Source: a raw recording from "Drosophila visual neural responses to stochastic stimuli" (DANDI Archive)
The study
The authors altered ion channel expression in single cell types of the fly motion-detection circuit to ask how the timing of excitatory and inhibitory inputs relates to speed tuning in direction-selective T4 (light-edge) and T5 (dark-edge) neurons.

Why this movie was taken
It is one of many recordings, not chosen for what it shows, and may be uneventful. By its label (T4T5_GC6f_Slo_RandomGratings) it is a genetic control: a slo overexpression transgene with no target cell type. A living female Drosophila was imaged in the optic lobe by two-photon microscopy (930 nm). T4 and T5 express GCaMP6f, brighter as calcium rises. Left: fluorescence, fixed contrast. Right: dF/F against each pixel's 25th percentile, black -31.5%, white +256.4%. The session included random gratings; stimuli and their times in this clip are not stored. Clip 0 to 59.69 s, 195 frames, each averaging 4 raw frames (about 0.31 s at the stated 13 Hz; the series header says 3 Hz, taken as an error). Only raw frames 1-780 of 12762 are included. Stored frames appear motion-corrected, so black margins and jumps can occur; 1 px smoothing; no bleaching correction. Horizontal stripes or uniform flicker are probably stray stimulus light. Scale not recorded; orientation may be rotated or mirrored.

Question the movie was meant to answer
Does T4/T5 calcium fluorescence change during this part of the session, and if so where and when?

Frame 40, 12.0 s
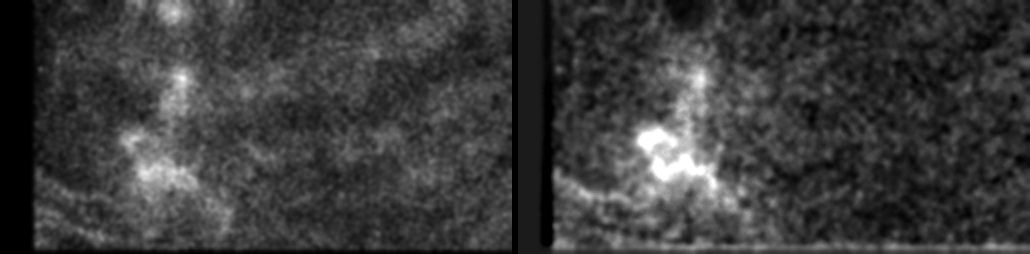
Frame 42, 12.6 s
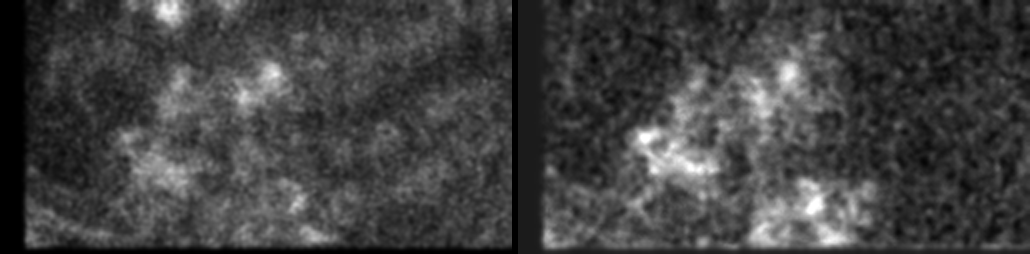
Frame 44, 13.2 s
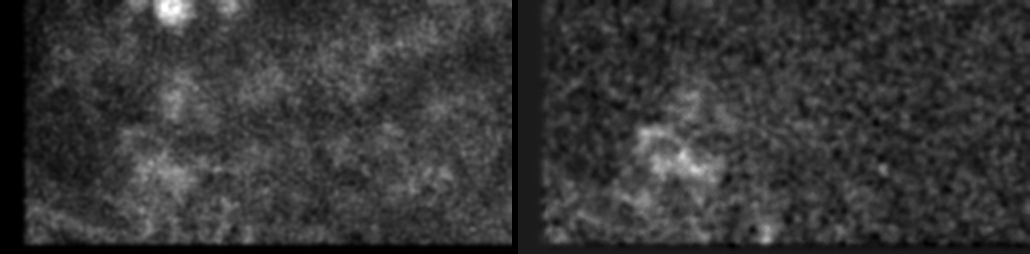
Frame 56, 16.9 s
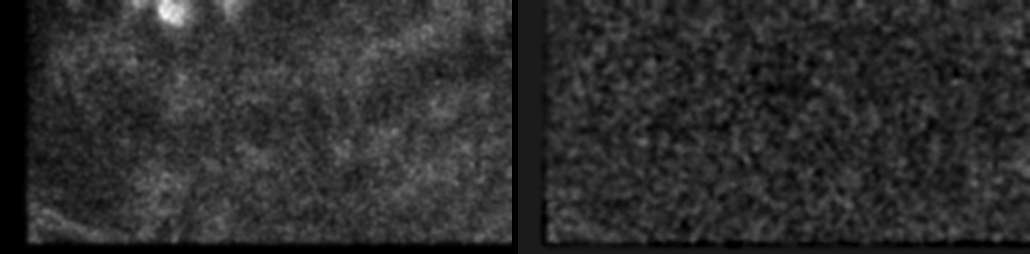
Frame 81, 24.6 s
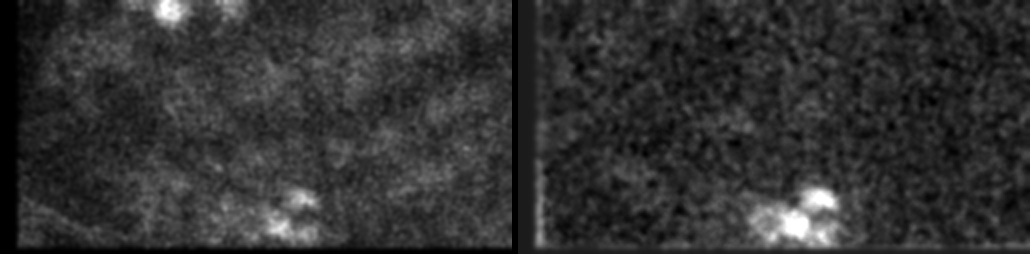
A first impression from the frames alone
Calcium waves cross the same neuropil twice in one direction, then twice in the reverse direction. Seen: activity passes between groups away from the near margin at 11.4-12.9 s and 23.4-24.9 s, and toward it at 34.2-35.4 s and 46.5-47.7 s. Tissue landmarks move far less than the peak does. The notes report similar timing in five other control flies and both directions in the same order in at least two, so spontaneous activity is unlikely. Inference: a single edge or narrow pattern swept over a retinotopic map and later reversed. A full-field grating of many bars should light several places at once, so one travelling peak is not the simplest expectation from the 'RandomGratings' label.

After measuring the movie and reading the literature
Moving edges sweep the fly's motion map
Activity in a fly's motion-sensing cells crosses the tissue one way twice and then back twice, at matching times in six of six flies, most simply because a pattern (probably a bright edge, then a dark edge) swept across the screen in each direction.

T4 and T5 cells map visual space onto the fly's optic lobe, so an object moving across the eye should appear as activity moving across tissue. That is what this recording shows. Peak calcium crosses the field away from the left margin at about 12.3 and 24.4 s, and back at 34.8 and 46.8 s, near 1 s per 100 pixels (4 of 4 waves, rank correlations 0.95-0.99 in size; frames). It survives without our re-registration, and four-frame averaging cannot create a sweep of this length. Quiet windows give 0 to 3 tiles against 20 to 83 in waves.

The cause is not observed: no stimulus log, stimulus-free recording or source Methods could be examined. The first reader inferred a single edge or narrow pattern swept and reversed. Matching episode times appear in six of six flies, which argues strongly against spontaneous activity, and 22 of 24 waves have the predicted direction. A reversed sweep at the same speed also predicts that each place's forward and reverse times add to a constant. For waves 1 and 3 this holds in five of five testable flies, strongly in four and weakly in 15982835; for waves 2 and 4 in two of three, failing in 15982835. Waves of a pair are 12.0 to 12.3 s apart with no measurable spread in 10 of 12 fly-pairs; 15982917 and 15983328 supply the exceptions.

Light edge followed by dark edge is a weaker inference. Dim, non-responding pixels brighten around wave 1 and wave 3, stay bright and darken with waves 2 and 4 in five of five judgeable flies, as stray screen light would. But in three of those flies brighter pixels rise two to seven times more, so calcium contributes, and in the main movie the rise begins 3 s before wave 1. A bar remains possible.

Waves sharing a direction usually share more pixels than opposite ones (waves 1-2 over 1-3 in five of six flies, waves 3-4 over 2-4 in six of six), as direction-specific layers would give. Measured band offsets are less consistent: 1.1 px between waves 1 and 3 in the main movie, and the wrong sign between waves 2 and 4 in 15983034.

The ingredients are established. The nearest paper opened, PMC8769539, imaged T4/T5 terminals with ON and OFF edges and describes retinotopy and opposed layers; PMC5582866 agrees. What remains is a space-time display of a known response. The finding is real and its broad reading is supported in these control flies, but ordinary. Its use is practical: part of the unrecorded stimulus sequence can be recovered from the images.

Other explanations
1. Bright then dark bar, or one narrow pattern, instead of edges. Fits the sweeps equally well; only the background plateaus favour edges, and these are partly calcium. About 0.2.
2. Light/dark order reversed or a single contrast throughout, with baseline calcium making the plateaus. About 0.05.
3. Full-field random gratings. Many bars should light several places at once, not one ridge. About 0.02.
4. Spontaneous travelling waves. The same times in 6 of 6 flies speak against it. Under 0.01.
5. Motion, registration, averaging or clip selection. The sweeps survive without re-registration in main, and 15983034 shows four sweeps with 0.2 px SD motion. Four-frame averaging limits timing to 0.31 s and cannot create a sweep lasting 1-2 s; smoothing of 1 px cannot carry a peak over 100 px; dF/F baseline sets amplitude, not order. Under 0.01.
6. Passive spread through tissue. Does not predict shared times between flies or fixed forward+reverse sums. Under 0.01.

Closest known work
Nearest opened: PMC8769539 (Henning et al. 2022, passages read). GCaMP6f in T4/T5 axon terminals of the lobula plate, ON and OFF edges in four and eight directions, used to pick regions and measure tuning; states retinotopy and opposed tuning of layers A and B. Same: cells, indicator, edge logic, layers. Differs: passages read do not plot a travelling peak or its reversal over time. That display is all that is left, and it follows directly from retinotopy plus a moving edge.
PMC5582866 (Haag et al. 2017, passages read): T4 ON, T5 OFF, direction by layer, columnar retinotopy, edges used. Differs: no sweep map in passages read.
PMC5047565 (passages read): T4/T5 terminals, gratings activate separate layers. Differs: full-field gratings.
PMC13211874 (passages read): T4/T5 tuning with C2/C3 blocked. Differs: manipulation, no sweep map in passages read.
PMC8371135 opened, no matching passage. PMC12488493 abstract opening only.

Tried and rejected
- Mask-based timing mixed steady bright groups with the sweep; replaced by tile peaks, but its disagreements are reported.
- Linear split of stray light and calcium: unstable slopes. Dim/bright comparison shows the background is not purely additive, so light/dark confidence was cut from 0.85 to 0.7.
- Layer displacement by column centroid: inconsistent between flies; overlap counts used instead.
- Quiet-window control: clean in main; a few tiles (0-6) in four other flies; fails in 15983328 after its field jump.
- Source Methods: not retrievable.

